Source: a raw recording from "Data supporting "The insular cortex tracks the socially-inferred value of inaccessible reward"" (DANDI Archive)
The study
Male mice learned that a cue predicts a milkshake reward. On separate days the cue came with the reward out of reach while three, one or no other mice could get it. The authors ask how the anterior insular cortex represents such a reward, and whether exclusion changes responses to pain. A test with innocuous and painful stimuli followed each session.

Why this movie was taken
It is one of many recordings from that test, here after one-mouse exclusion, and was not chosen for what it shows. Awake wild-type C57BL/6J male Cage20-M3, highest social rank in its cage. A head-mounted one-photon miniscope images GCaMP7f (brighter when neurons are active) through a GRIN lens. Left: fluorescence, fixed contrast. Right: dF/F of the same field against each pixel's 25th percentile in this clip, -4.6% (black) to +39.7% (white), lightly smoothed. The clip is 59.7 s, from 2.8 min into a 23 min recording; 200 frames about 0.3 s apart, each averaging 3 raw frames. Light touch (0.16 g von Frey filament) is logged at 14.9 s, perhaps approximately. Scale not recorded. The stored movie was motion-corrected, 8-bit and apparently spatially filtered: dF/F is only relative, and dark halos may be artefacts.

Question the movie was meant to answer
Does activity in the imaged field change around the light touch, and if so where and when?

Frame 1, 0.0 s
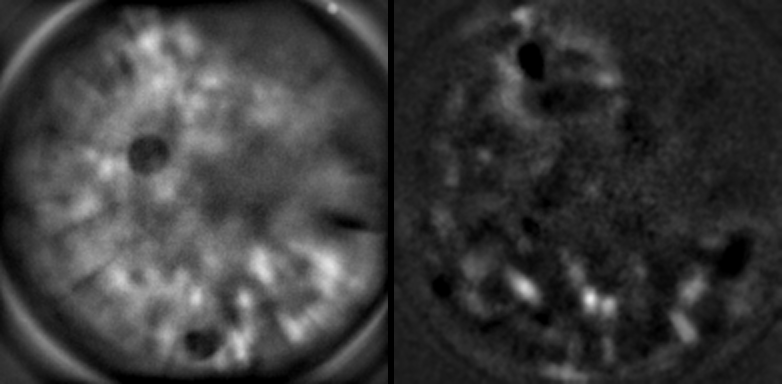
The anterior insular cortex of this awake mouse is already active about 15 s before the logged touch. Its neurons combine taste and reward value with signals from the body, including touch and pain, through inputs that in other work include the thalamus, amygdala and other cortex (PMC7538160). When a neuron fires, calcium enters through voltage-gated channels and binds GCaMP7f, which brightens quickly and fades more slowly, so each glow reports recent spiking rather than single spikes. The test asks whether a 0.16 g filament, too light to be expected to hurt, recruits these cells in an animal recently excluded from a reward.

Several compact spots, probably single cells or small clusters, stand well above their own low-activity level along one margin of the lens field, while most of the tissue stays near baseline. This looks like sparse ongoing firing, so a touch response must exceed it. Around a cell-free-looking dark disc the tissue is mostly quiet, but farther out a weak, broad arc of signal is probably pooled neuropil or out-of-focus cells. It borders a sharp, cell-sized oval below baseline. Because each point is compared with its own level over the whole clip, the oval may simply be a cell that is less active now than usual, perhaps deepened by a filtering halo, so I would not call it inhibition. The persistent dark discs in the fluorescence may be vessels or obstructions.

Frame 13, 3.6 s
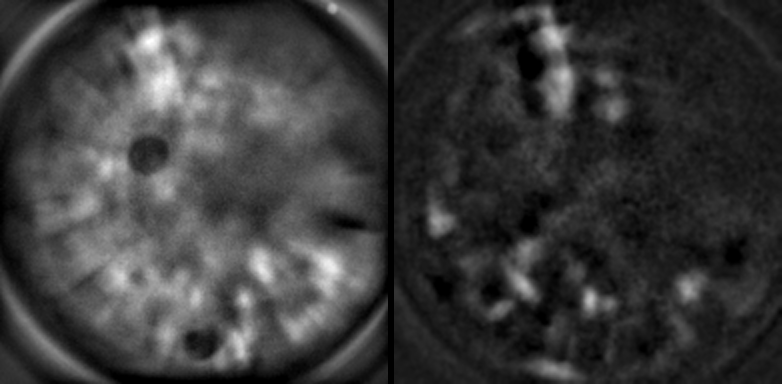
Activity in the insular cortex shifts between groups of neurons about 11 s before the logged touch, so this change belongs to the ongoing background. Opposite the margin that was active at the start, an elongated patch beside the below-baseline oval begins to rise by about 1.8 s and climbs fastest from 2.4 to 3.6 s. Fluorescence rises there too, and a small spot nearby strengthens alongside it. This build-up over one to two seconds probably reflects repeated firing by several neighbouring cells, summing calcium faster than it is cleared, perhaps driven by shared input or the mouse's movement or arousal.

The earlier arc on the oval's other side fades meanwhile. The lens rim barely moves, so separate groups changing their firing is likelier than a sideways tissue shift. The oval lightens, then darkens again as its neighbour brightens, which fits a filtering halo over a quiet cell better than inhibition.

Several initially bright cells dim gradually, consistent with firing slowing while GCaMP7f releases calcium. A side-margin spot strengthens, and weaker spots join one still-active cluster by 3.6 s.

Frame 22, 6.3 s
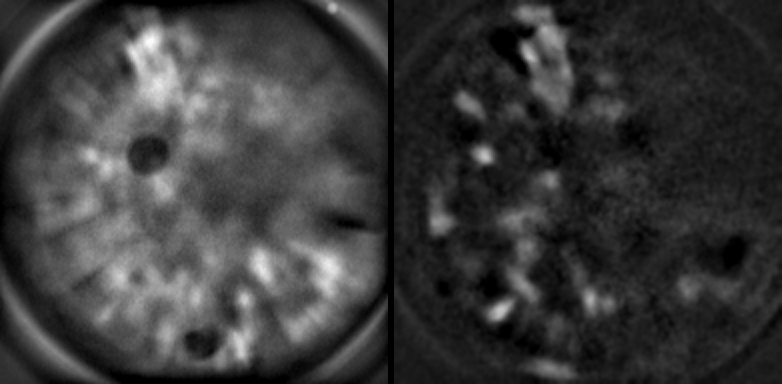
Insular neurons that had been near baseline now join the ongoing activity, still more than 8 s before the logged touch. Between 3.6 and 4.2 s, three separate spots, probably single cells or small clusters, light up almost together: two beside the below-baseline oval and one bordering the dark disc. Such close onsets suggest shared input, perhaps linked to movement or arousal, though chance is possible. Their courses then diverge: the elongated one peaks around 4.5–4.8 s and fades, the small one beside it weakens sooner, and the one at the disc persists. That argues against a single whole-field shift.

A second wave is staggered: a diffuse patch emerges from about 5.4 s, and a compact cell beside the disc rises sharply by 6.0–6.3 s. An elongated source also lights up within part of the formerly dark oval. The lens rim hardly moves, so a cell that had been quiet there has probably begun firing, which makes the earlier darkness rest rather than inhibition. One cell near the initially active margin strengthens while a neighbouring group fades. This turnover makes isolated later flashes weak evidence of a touch response.

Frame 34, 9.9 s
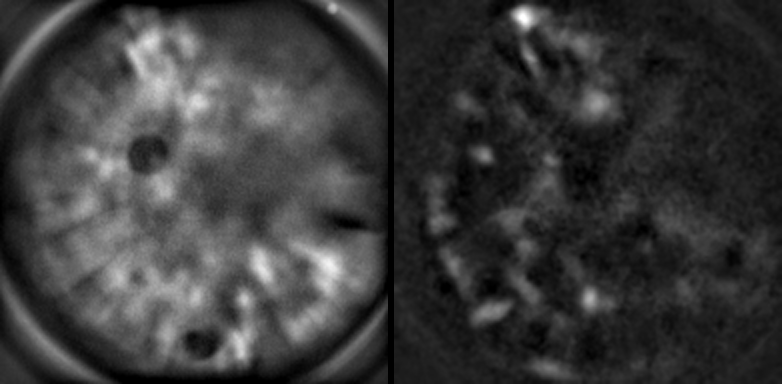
The insular population keeps exchanging active members, still about 5 s before the logged touch. The elongated patch that built up earlier has been dimming since about 4.5 s and falls to roughly half its remaining strength over this interval, probably as its cells slow their firing and calcium is pumped out. A thin streak, the source that lit up within the dark oval, stays visible beside it. As the patch declines, a compact source at the same lens margin climbs by 7.5 s, stays strong through 8.7 s and is only slightly weaker at 9.9 s. Such sustained brightness suggests repeated spiking, though a lens-edge source is sensitive to tissue shifts.

A second compact source then rises sharply between 9.3 and 9.9 s within a previously dim, diffuse patch, and raw fluorescence increases there too. This fits a burst in one cell or a small cluster standing out from neuropil or out-of-focus signal.

Elsewhere, the bright cell beside the disc dims slowly, while side-margin cells gain a weak neighbour. The below-baseline oval has largely gone because part of it now holds the active streak, which fits a quiet cell becoming active better than inhibition being lifted.

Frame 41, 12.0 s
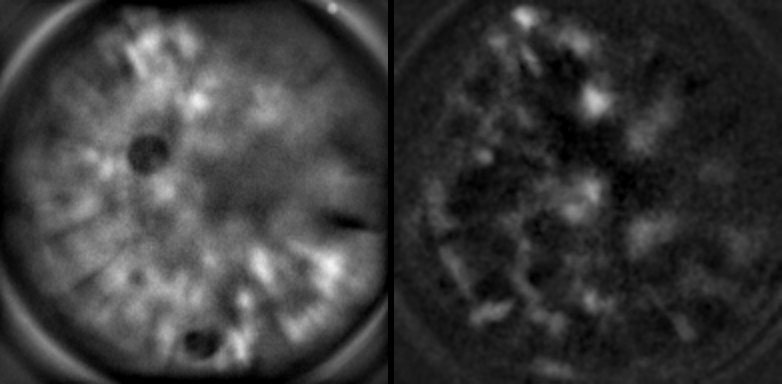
The insular population recruits a new group nearer the middle of the lens field, about 3–4 s before the logged touch. Two adjoining spots emerge around 10.5 s and strengthen through 11.4 s into a joined patch that persists at 12.0 s, probably neighbouring cells firing repeatedly and sharing some blurred signal. The source that rose at 9.3–9.9 s climbs further until about 10.8–11.4 s and then holds, so its firing is probably sustained rather than one brief burst.

Two broader, dimmer patches follow in sequence, one building from about 10.2 s and the other mainly after 11.4 s. Their soft edges suggest neuropil or out-of-focus cells. These staggered onsets, while the lens-margin source and several older spots fade, argue against a single tissue shift and may reflect spreading shared input or a change in arousal. The darkening between active groups could be a filtering halo. Because the touch log may be imprecise, this rise weakens the pre-touch baseline but cannot be assigned to touch.

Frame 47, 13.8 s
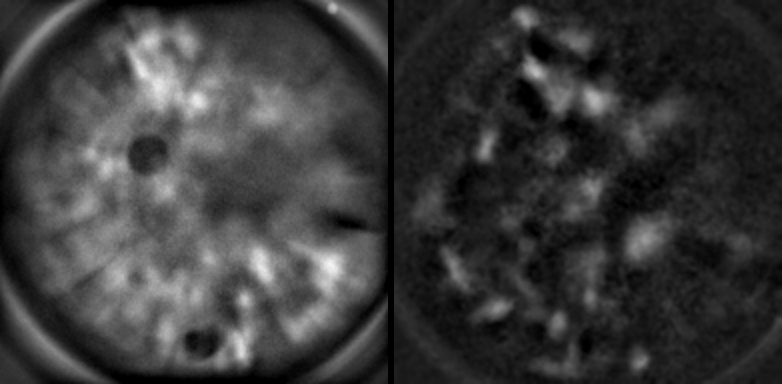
Another insular group joins the activity just before the logged touch, at the end of the densest run of new onsets so far. From about 13.2 s, a band of tissue between the lens margin and the still-active compact source climbs quickly, first as a streak and then as an adjoining patch, and raw fluorescence rises there too. Several neighbouring cells are probably starting to fire together. The sharp below-baseline strips flanking the band may be filtering halos that exaggerate its edges; the lens rim barely moves, so a sideways tissue shift contributes little. A faint glow over the dark disc itself suggests scattered light, since an obstruction should not fire.

Other cells follow separate courses. The broader patch that began before 12 s builds steadily, consistent with sustained firing, while the central joined patch fades. A small spot at the opposite margin rises by about 13.2 s and then weakens, and a spot to one side of the disc lengthens as a neighbour brightens.

The band's rise leads the log by 1–2 s, so movement, anticipation of the filament or imprecise timing all remain possible.

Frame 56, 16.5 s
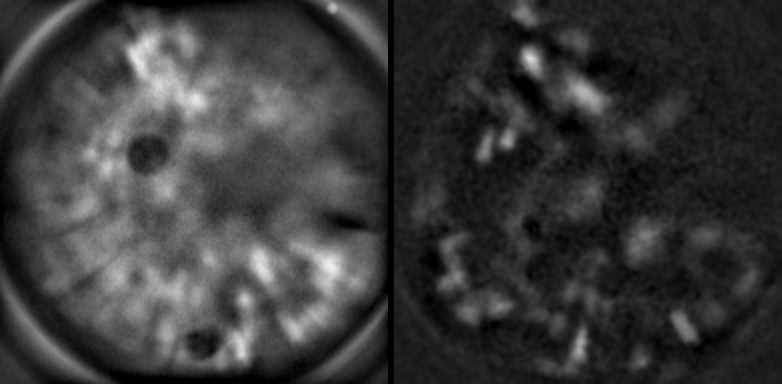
Around the logged touch, the insular population changes members rather than surging as a whole, but several sources start almost together. A weak one on the flank of the lens-margin group rises at 14.7–15.0 s. At 15.0 s the lower part of the side-margin group, a streak at the second dark disc's edge and a compact source between the first disc and the side margin all begin to climb. The compact source, probably one cell or a small cluster, is the clearest candidate response: quiet until now, absent at 14.7 s, faint at 15.0 s, strong by 15.6 s and only slightly dimmer at 16.5 s. Its elongated neighbour peaks near 14.7 s and fades, and the lens rim barely moves, so separate firing is likelier than tissue shift.

This fits touch-related input, but also arousal, chance or ordinary turnover: even more sources switched on in the two seconds before the log. A lower-sector source that emerges by 16.2 s had already lit at about 10 s, so it is a weak candidate.

The band that rose before the log peaks near 14.7–15.0 s, its lens-margin end near 15.6 s, and the large round patch fades. One trial cannot assign these changes to touch.

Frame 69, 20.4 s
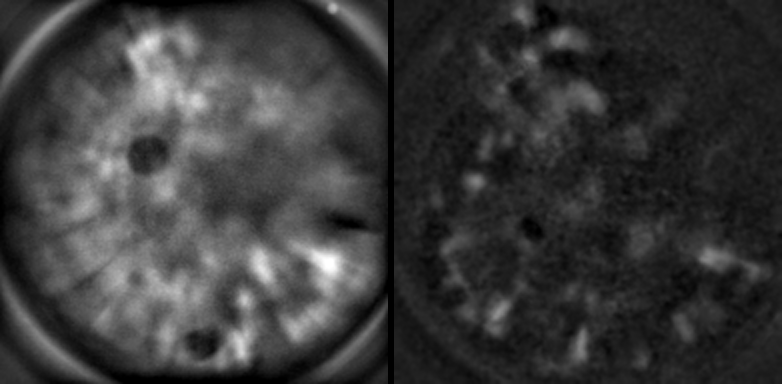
The insular population mostly relaxes 2–5 s after the logged touch. The compact candidate-response source is still clear at 17.1 s, then sinks to about a third of its peak by 20.4 s, faster than its elongated neighbour. This takes longer than GCaMP7f itself needs to dim (half-decay about 0.3 s in fly visual neurons; PMC10060165), so firing probably tapers off rather than stopping at once, unless calcium is cleared unusually slowly. The two strongest sources near the lens margin dim over the same seconds, as do the round patch and much of the side-margin group, so the decay is not specific to the candidate. The compact source at the lens margin itself brightens again near 17 s before it too fades.

Different cells switch on late. A compact source farther along the side-margin flank of the disc is faint at 18.6 s and peaks around 19.8 s. A streak near the opposite margin starts about 19.2 s and strengthens by 20.4 s, with raw fluorescence rising too. Several neighbouring cells probably fire there. Onsets about 4 s after touch seem late for direct sensory drive; arousal, movement or ordinary turnover is likelier, unless the log is early.

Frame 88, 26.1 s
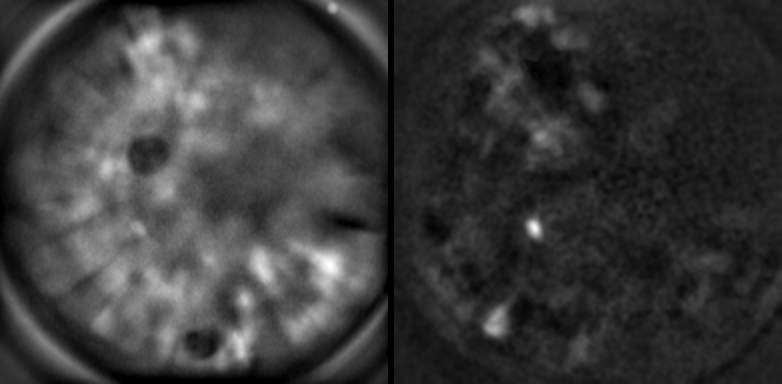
The insular population keeps settling 6–11 s after the logged touch, with activity narrowing to fewer cells. The late streak near the opposite margin and the late compact source beside the disc both fade over about 3 s, as expected when firing slows and calcium is cleared, and the round patch shrinks. A side-margin group reverses course and strengthens after 24.3 s.

The most striking newcomer is a tiny source below the disc. It starts below baseline at 20.4 s, is faint by 22.2 s, hesitates near 24.3 s, then climbs steeply to 26.1 s, with raw fluorescence rising too. One in-focus neuron firing repeatedly is the likelier reading, since the source holds its position and is only slightly narrower than other compact sources, but its passage from below to above baseline leaves room for a bright particle moving into focus. It is too late for direct touch drive.

A diffuse glow over the disc rises by 22.2 s and persists. An obstruction cannot fire, so scattered light or displacement, exaggerated by its low baseline, is likelier.

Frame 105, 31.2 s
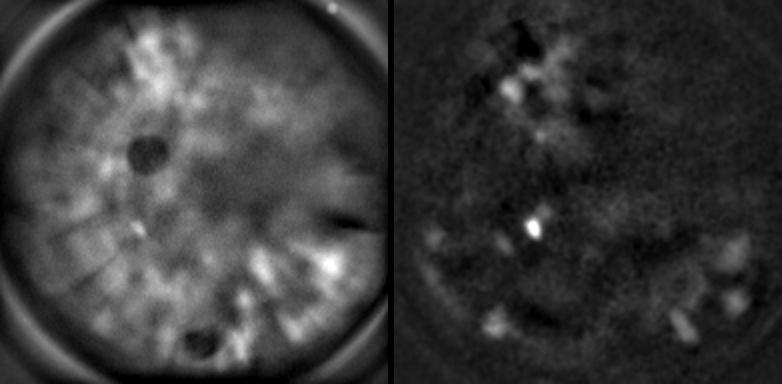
The insular population stays sparse until about 30 s, then recruits several separated groups almost together, roughly 15 s after the logged touch. Between 30.3 and 31.2 s, two compact spots and a broader patch appear between the dark disc and its nearest lens margin, partly filling a below-baseline area. In the opposite lower sector, a streak already present at 30.3 s, the same one that lit at about 10 and 16 s, is joined by two more sources. Shared input linked to arousal or movement is plausible, but the timing is too late for direct touch drive. Dark patches also rearrange among the first group. The lens rim barely moves, so these are probably quiet cells and filtering halos rather than a tissue shift.

The tiny source below the disc keeps climbing until about 27.9 s and then stays near the display ceiling, which could hide further changes. An adjoining, dimmer patch appears by 27.9 s, probably a neighbouring cell. The source's steady position fits sustained firing and argues against a large whole-field shift, though a bright particle remains possible. The glow over the disc fades slowly.

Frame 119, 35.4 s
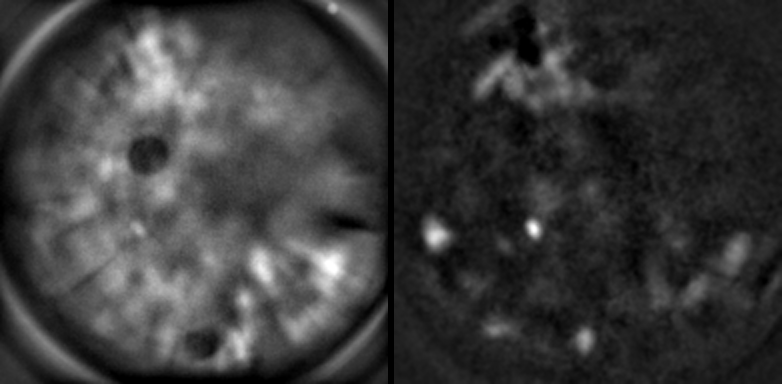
The insular groups recruited near 30 s now take separate courses, 16–20 s after the logged touch. Between the dark disc and its nearest lens margin, the separate spots join into one patch by 32.7 s, probably several cells and their neuropil sharing blurred signal. The patch then dims slightly while a streak beside it emerges around 33.9 s and strengthens to 35.4 s. The below-baseline area next to it persists; the lens rim stays still, so a quiet cell or filtering halo is likelier than a shift.

A side-margin source climbs from faint at 31.2 s to strong by 32.7 s and stays there, which fits sustained firing in a cell or small cluster. Meanwhile the lower-sector sources rise and fade at different times, arguing against one shared drive throughout.

The compact spot that appears by 33.9 s overlies the second dark disc, so displacement or scattered light over a low baseline is as likely as firing. The tiny source below the first disc finally shrinks and dims, consistent with slowing firing, though a bright particle drifting slightly out of focus remains possible.

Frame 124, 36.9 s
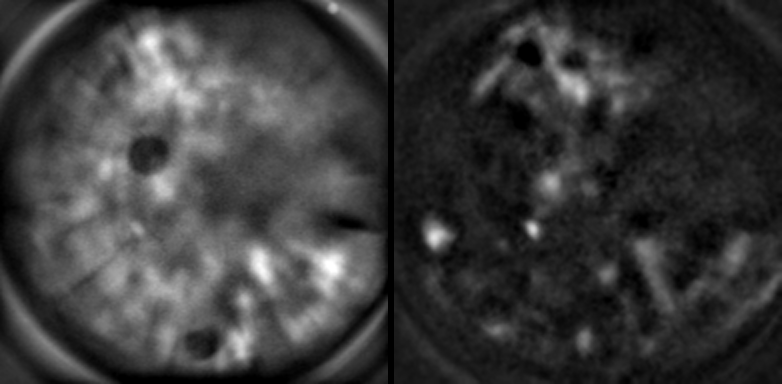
Several insular groups brighten nearly together 21–22 s after the logged touch, probably under a shared drive that accompanies a small movement. A round patch just below the first dark disc rises from faint at 35.4 s to a plateau near 36.6 s. Its raw fluorescence also rises, so a cell or small cluster firing repeatedly, with blurred neuropil, is plausible. Toward the nearest lens margin, one part of the active patch intensifies from 36.0 s while its other side dims, suggesting different cells are now leading.

A long, straight streak in the opposite lower sector starts at about 36.0 s and peaks by 36.6 s. The lens rim, which cannot fire, jumps very slightly sideways at 36.3 s, after these rises have begun, so the mouse probably moved. That jump is far too small to produce them, and would dim the streak rather than brighten it. The rim also brightens and stays bright, so a small focus change could still add to the streak.

The side-margin source stays strong, while the tiny source and the spot over the second disc keep dimming. The timing remains too late for direct touch drive.

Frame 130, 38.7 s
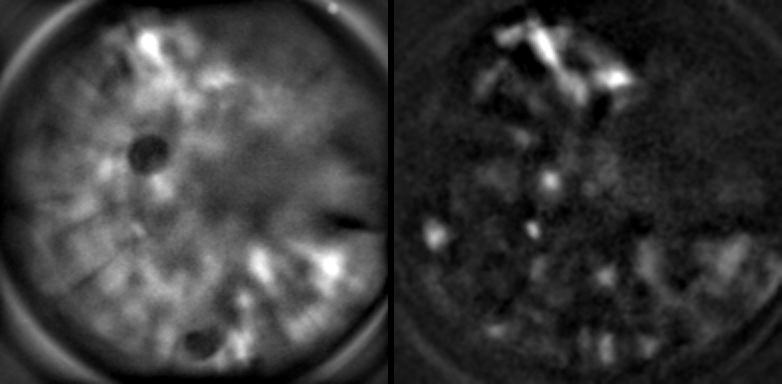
The insular cells near the lens margin closest to the first dark disc become the most active group 22–24 s after the logged touch, with the lead again passing between neighbours. A compact source on the group's flank climbs from a diffuse patch at 37.2 s to near the display ceiling by 38.4 s, while the marginward part of the central streak strengthens steadily to 38.7 s. Raw fluorescence rises at both, so repeated firing in at least two cells or clusters is likely, although below-baseline tissue still exaggerates their edges. The streak's inner end and an older side streak fade meanwhile.

The round patch below the disc sharpens, peaks around 37.5–37.8 s and then dims slightly, as expected when a burst slows.

In the opposite sector, the long streak breaks up and fades gradually over about 2 s, although the lens rim has already moved back. A slow decline like the other sources' fits slowing firing better than a transient shift. Faint bars over and beside the second disc after 38.1 s are doubtful as firing, because the disc itself should not fire.

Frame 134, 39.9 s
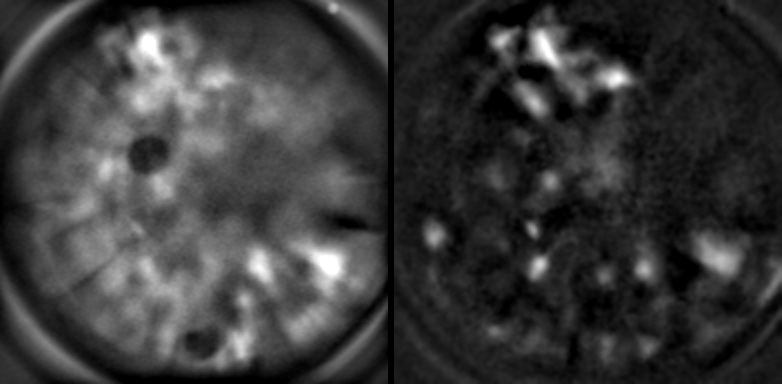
The insular population recruits cells in several separated places 24–25 s after the logged touch, while the recently leading groups hold or fade. Between the first dark disc and its nearest lens margin, an elongated source climbs steadily from faint at 39.0 s to strong by 39.9 s. Below the tiny source, another compact spot rises mostly by 39.6 s. In the opposite sector, two patches sharpen and brighten together. Repeated firing under shared input, perhaps arousal or movement, could explain such close onsets.

The lens rim is again slightly displaced, which suggests that the mouse moved, but by far too little to make these sources appear. Dark areas deepen beside the elongated source and between the opposite-sector patches, as filtering halos or quiet cells would. A thin curved line appears beside the new compact spot, possibly a vessel edge rather than a neurite, so a small focus change is not excluded.

A broad central glow strengthens slightly, probably neuropil or out-of-focus cells. The round patch below the disc keeps dimming, as does the central streak's inner end, consistent with slowing firing. Touch is too remote to drive this directly.

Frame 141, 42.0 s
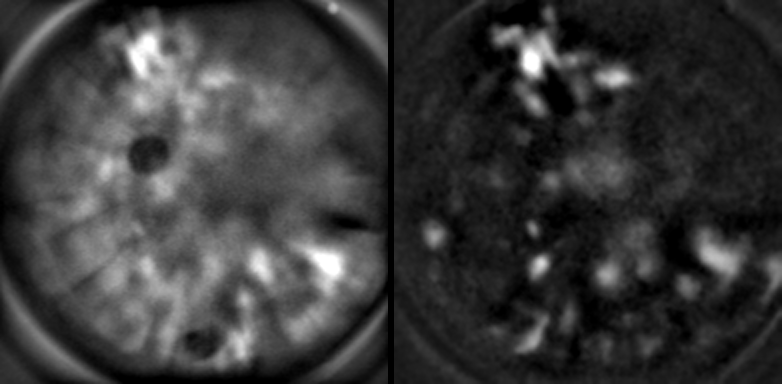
The insular group near the lens margin changes leader again, 25–27 s after the logged touch. A compact source beside the central streak is just discernible at 40.8 s, strong by 41.4 s and near the display ceiling by 41.7–42.0 s, while the streak itself and the elongated source dim. Raw fluorescence also rises there, so a fast burst in one cell or a tight cluster is likely. A sharp below-baseline oval deepens alongside it over the same second, which suits a filtering halo or small tissue shift better than inhibition of neighbours.

Recruitment in the opposite sector is slower and staggered. One compact spot strengthens gradually from 40.5 s as diffuse signal, probably neuropil, builds nearby; a streak beside the second disc grows mainly by 41.4 s; another spot emerges only by 41.7–42.0 s. These separate courses favour turnover among cells over one shared drive. Brightening at the adjacent lens edge remains doubtful as firing.

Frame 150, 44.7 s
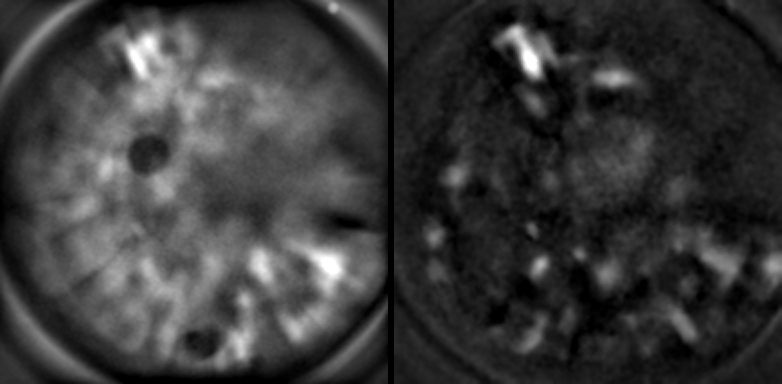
The insular population fragments into brief, staggered episodes 27–30 s after the logged touch, while its leading source near the lens margin stays active. That source, beside the first dark disc's nearest margin, remains near the display ceiling until 44.7 s, so its firing is probably sustained; the flanking below-baseline oval lightens only at the end.

In the opposite sector, a small compact spot rises by 42.6 s, peaks near 42.9–43.2 s and then declines, as expected of a short burst in one cell. The large patch near the side margin dims while signal extends into tissue beside it from about 43.8 s, probably as neighbouring cells take over. A streak emerges at 43.2 s and strengthens through 44.4 s, and across the field a new spot appears by 44.4 s. These separate onsets favour turnover over one shared drive.

The central glow spreads into a curved band, then becomes diffuse, suggesting neuropil or out-of-focus cells, though blood-volume or focus changes could contribute. A faint rim around the first disc near 43.8–44.4 s hints at slight tissue shift.

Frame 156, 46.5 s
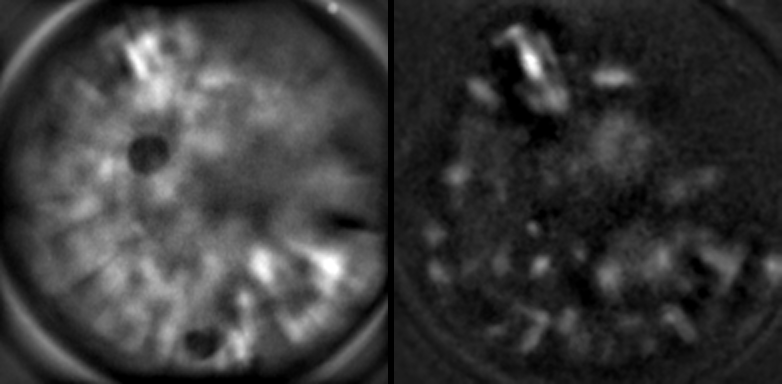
The insular group near the lens margin spreads inward, toward the first dark disc, 30–32 s after the logged touch. A faint patch on its inner end broadens from about 45.0 s and strengthens through 46.5 s, with raw fluorescence rising too, while the leading source dims slightly. Neighbouring cells are therefore probably joining as the leader's firing slows. Tissue just beyond the patch falls below baseline as it brightens, again more like a filtering halo than inhibition. On the group's flank, a separate compact spot is barely visible at 46.2 s but clear by 46.5 s, suggesting a fresh burst.

Across the field, a diffuse patch between the central glow and the second disc's sector builds from about 45.3 s, and a weak streak appears toward the side margin by 45.6–45.9 s. The central glow itself contracts into a rounder patch without brightening much, consistent with a changing neuropil or out-of-focus contribution. These staggered changes still look like ongoing turnover, too late for direct touch drive.

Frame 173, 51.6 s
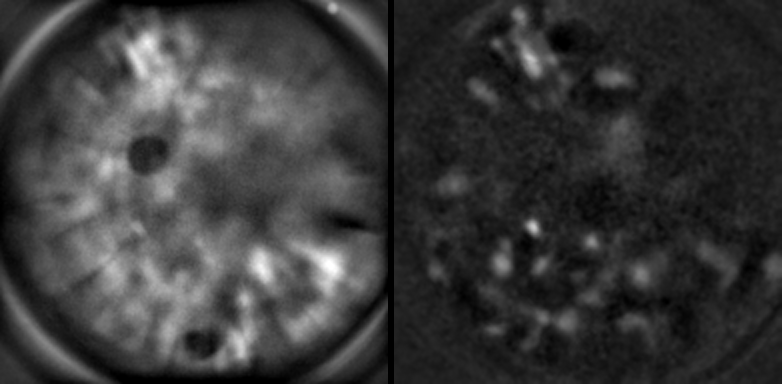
The insular population turns over again 32–37 s after the logged touch, with brief episodes starting in separate places. The flank spot near the first dark disc's closest margin peaks around 47.4 s and then fades over about 4 s, as expected when firing tapers off and calcium is cleared. It lies where a weaker source rose at the logged touch, so that cell also fires without a logged stimulus. In the opposite sector, activity concentrates into one compact source by 48.3 s before declining. A two-lobed source below the disc, probably adjoining cells, instead holds from 48.3 s to about 50.7 s, suggesting more sustained firing.

The tiny source below the disc stays weak until 49.8 s, then brightens sharply by 51.6 s, with raw fluorescence rising too. A second episode at the same position favours a neuron resuming firing, though a bright particle moving back into focus remains possible. Nearby, another compact spot emerges from faint signal after 49.8 s.

The lens-margin group's inward extension fades. A spot at its outer end strengthens within about a second, close to where a source peaked near 8 s. The lens rim hardly moves, so renewed firing is likelier than displacement.

